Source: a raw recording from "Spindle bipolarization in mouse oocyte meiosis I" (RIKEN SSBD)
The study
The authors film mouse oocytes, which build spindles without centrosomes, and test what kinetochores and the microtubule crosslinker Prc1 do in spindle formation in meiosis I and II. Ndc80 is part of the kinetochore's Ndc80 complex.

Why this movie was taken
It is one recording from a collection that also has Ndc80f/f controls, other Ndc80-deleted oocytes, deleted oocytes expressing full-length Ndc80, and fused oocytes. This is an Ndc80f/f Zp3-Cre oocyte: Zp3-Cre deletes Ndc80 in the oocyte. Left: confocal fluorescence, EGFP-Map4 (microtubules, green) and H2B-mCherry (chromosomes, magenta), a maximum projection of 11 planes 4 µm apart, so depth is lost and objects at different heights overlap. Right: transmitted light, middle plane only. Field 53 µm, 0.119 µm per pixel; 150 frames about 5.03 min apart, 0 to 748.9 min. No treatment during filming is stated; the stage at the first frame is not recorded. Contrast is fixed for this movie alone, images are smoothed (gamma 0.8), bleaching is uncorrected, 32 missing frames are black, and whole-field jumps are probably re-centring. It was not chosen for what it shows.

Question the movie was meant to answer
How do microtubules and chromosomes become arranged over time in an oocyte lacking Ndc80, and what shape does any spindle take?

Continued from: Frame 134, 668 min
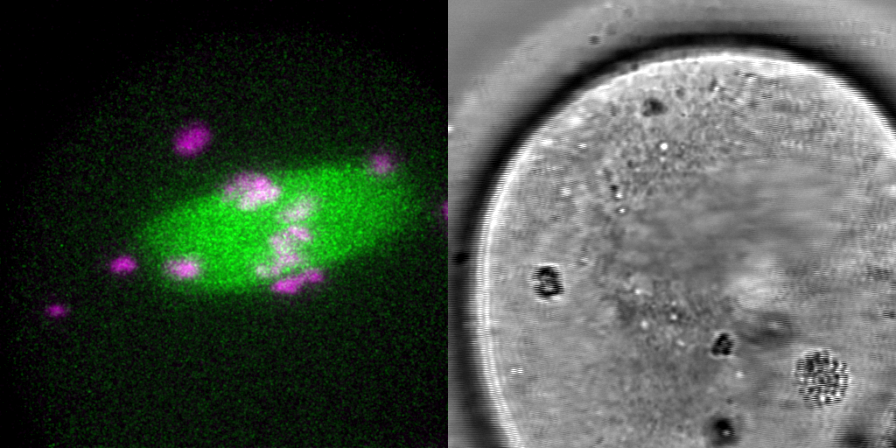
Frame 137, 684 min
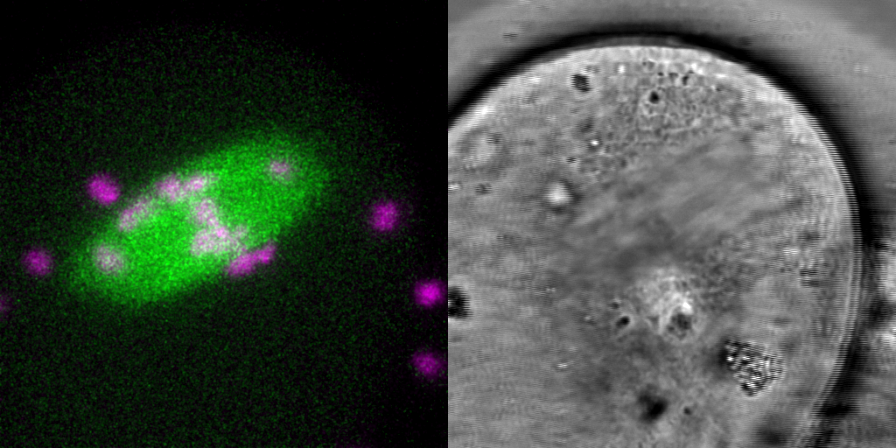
The oocyte keeps a bipolar-like spindle about 32 µm long and shows no anaphase, but its chromosome band loosens on one flank. The compact H2B-mCherry cluster there stretches along the spindle edge by 674 min. By 684 min one body lies about 5 µm from the rest, toward the end that already has a stranded chromosome. Motors acting through lateral contacts could pull it out of the group without Ndc80, although a roll could help spread overlapping bodies.

At the opposite end, a chromosome that lay at the spindle's edge now overlies EGFP-Map4 about 3 µm nearer mid-spindle, so inward and outward transport continue together. The central group stays near the middle.

The spindle turns by roughly 15°, probably partly with the oocyte. The outlier off the flank comes about 4 µm closer but shows no microtubule link, so capture is not established. The shifted field reveals two chromosomes beyond the oocyte's mid-plane margin, again consistent with loss into polar-body material.

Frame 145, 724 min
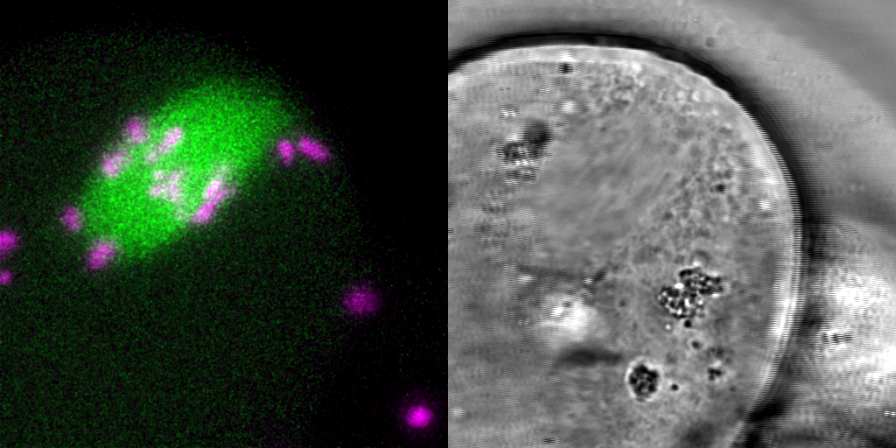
The oocyte moves one end of its bipolar-like spindle up to the cortex while losing its hold on chromosomes near both ends. EGFP-Map4 closes a gap of roughly 5 to 7 µm to the mid-plane margin, gradually until about 719 min. The spindle turns by 10 to 15° and becomes slightly shorter and broader, about 29 by 15 µm, mostly after 719 min. Actin-driven positioning, as known in mouse oocytes, probably contributes, although tilt could account for some shortening.

The chromosome that had entered the spindle and slipped back now slides outward to the tip by 709 min and just past it by 719 min. At the cortical end, another reaches the edge by 709 min and lies outside by 719 min, so its earlier inward move did not last. A further one stays about 12 µm from mid-spindle until then, suggesting the turning spindle slips past it for want of firm attachment.

The central H2B-mCherry chromosomes separate into several bodies by 719 min, many lengthwise along the axis, consistent with lateral contact. They still form a loose band, without anaphase. The outlier off the flank comes nearest at about 699 min and then drifts away, weighing against capture. Another free chromosome, beyond the non-cortical end, closes in from about 20 µm to 13 µm from mid-spindle along the axis and lies beside the edge by 724 min; spindle turning and shortening could bring them together without active transport.

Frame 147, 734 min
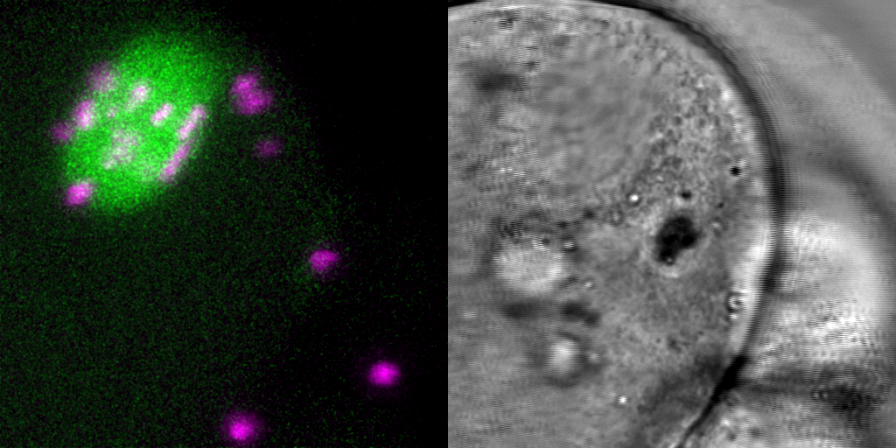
The oocyte is probably tipping its spindle out of the viewing plane rather than dismantling it. EGFP-Map4 marks an array that shortens in projection from about 29 to 23 µm in ten minutes and turns by roughly 20°, while its width stays near 15 to 16 µm. Distant chromosomes keep their spacing and direction, so the spindle probably pivots within the oocyte near the cortex, although real shortening cannot be excluded.

Chromosomes slide along it unevenly. Two H2B-mCherry rods on one flank, overlapping at 724 min, lie end to end by 734 min and together span nearly 10 µm. Foreshortening would not lengthen this pair, so lateral motor-driven sliding is likely, though a roll about the long axis could unmask overlap. Most resolved rods point along the spindle, supporting lateral rather than stable end-on contact.

The free chromosome that had reached the spindle's edge moves along it and adjoins the opposite flank group by 734 min, while the one that had slid out of the spindle stays at the lower end, now apparently closer to that group. Contact can therefore still be made late and without Ndc80, probably laterally, although the turning and tipping spindle may partly have swept up the free chromosome in projection. The bodies beyond the cortical end remain unincorporated, and no anaphase occurs.

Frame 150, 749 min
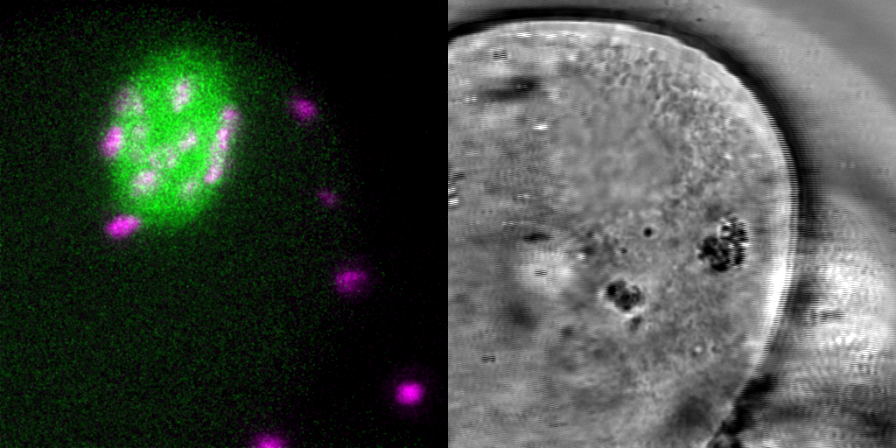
The oocyte keeps tipping or shortening its probable meiosis II spindle and still shows no anaphase or plate at the end of the recording. EGFP-Map4 now marks an oval about 22 by 15 to 16 µm, turned by a further 10 to 15°. Continued pivoting near the cortex remains plausible, but real compaction cannot be excluded.

The H2B-mCherry rods on one flank keep their end-to-end, axis-parallel arrangement over about 9 µm and turn with the microtubules, so lateral contacts probably hold them without Ndc80. Other chromosomes overlie most of the array's projected length.

The chromosome beside the lower end turns with the spindle but stays at its edge, so its earlier approach did not become incorporation. The paired bodies beyond the other flank separate by 744 min. One ends about 3 µm farther from the spindle near the oocyte margin; the fainter one is lost from view, perhaps leaving the imaged depth.

Here, a bipolar-like array formed, but stable alignment never followed.

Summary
A mouse oocyte lacks centrosomes, so its microtubules nucleate from organizing centres and around chromatin, and motors and crosslinkers shape them into a spindle. Kinetochores use Ndc80 for end-on attachment and, in mouse oocytes, to recruit the crosslinker Prc1, which promotes Kif11-driven bipolarization (PMC12214816). This oocyte's nuclear envelope probably broke down at about 20 to 25 min. Its chromosomes scattered over some 33 µm around a microtubule ball (75 to 196 min), which became a lopsided mass with one arm (292 to 342 min) and then several uneven extensions (352 to 357 min), never two opposed poles. From 362 min the microtubule signal fell by about half, and a disordered anaphase I with attempted cytokinesis probably followed (to about 412 min), apparently losing some chromosomes into polar-body-like lobes. Microtubules regrew around the retained chromosomes from 412 min. This probable meiosis II array was a pole-less oval at 488 min, nearly round at 498 min, then stretched in steps into a bipolar-like spindle about 34 µm long by 568 min. Chromosomes gathered loosely at mid-spindle (603 to 658 min) without forming a plate, and some entered or left the spindle. The spindle neared the cortex by 719 min, then tipped or shortened to about 22 µm, with no second anaphase by 749 min.

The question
The movie answers this partly. Without Ndc80, the oocyte's first microtubule mass stayed irregular and its chromosomes scattered (75 to 357 min), about twice as widely at first as in an Ndc80f/f control and an Ndc80-rescued oocyte from the same dataset. Both of those had formed a bipolar spindle by about 315 to 340 min. The second array became an elongated, bipolar-like spindle with broad or unevenly tapered ends (488 to 583 min). Its chromosomes wandered along it, partly gathered at the middle (658 min), and often lay lengthwise at its edge (724 to 749 min), but never formed a stable plate. Another Ndc80-deleted oocyte behaved alike: a many-armed first array, then a long spindle with scattered chromosomes. Ndc80 therefore seems more important for bipolarity in meiosis I than in meiosis II, where kinetochore-independent pathways also support it (PMC12214816). Stable attachment is probably not the reason, because oocytes with an attachment-deficient Ndc80 still bipolarize in meiosis I (PMC12214816); Prc1 recruitment is likelier, but Prc1 is not imaged here. These are single oocytes, depth is lost, Ndc80 loss is not verified here, and the meiosis II identity is inferred.

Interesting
1. The oocyte probably entered anaphase I about 5.5 to 6 hours after envelope breakdown. The control took nearly 8 hours, and the other deleted oocyte about 6. Despite scattered chromosomes, the spindle checkpoint may not have held it back, since Ndc80 helps bring Mad1 and Mad2 to kinetochores (PMC3659288). I am moderately sure. Imaging securin and Mad2 alongside matched controls would test this, with forced Mad1 recruitment to kinetochores as a rescue.

2. Chromosome transport was reversible. One outlier moved about 6 µm inward onto the spindle (638 to 648 min), slid back to 11 µm from its middle by 668 min and left the end by 719 min, while another free chromosome joined the flank by 734 min. Chromokinesins, CENP-E or dynein could drive such moves through arms or lateral contacts. I am fairly sure of the moves but unsure of the cause, because tilt adds to them. Inhibiting each motor in deleted oocytes, with full-volume tracking of kinetochores, would separate them.

3. Microtubules persisted near cast-off chromosomes outside the oocyte, faintly visible around 573 to 658 min. Polar-body chromatin may keep nucleating or stabilizing them, or they may be midbody remnants. I am unsure. A membrane marker would settle the compartment, and microtubule washout with regrowth would test nucleation.

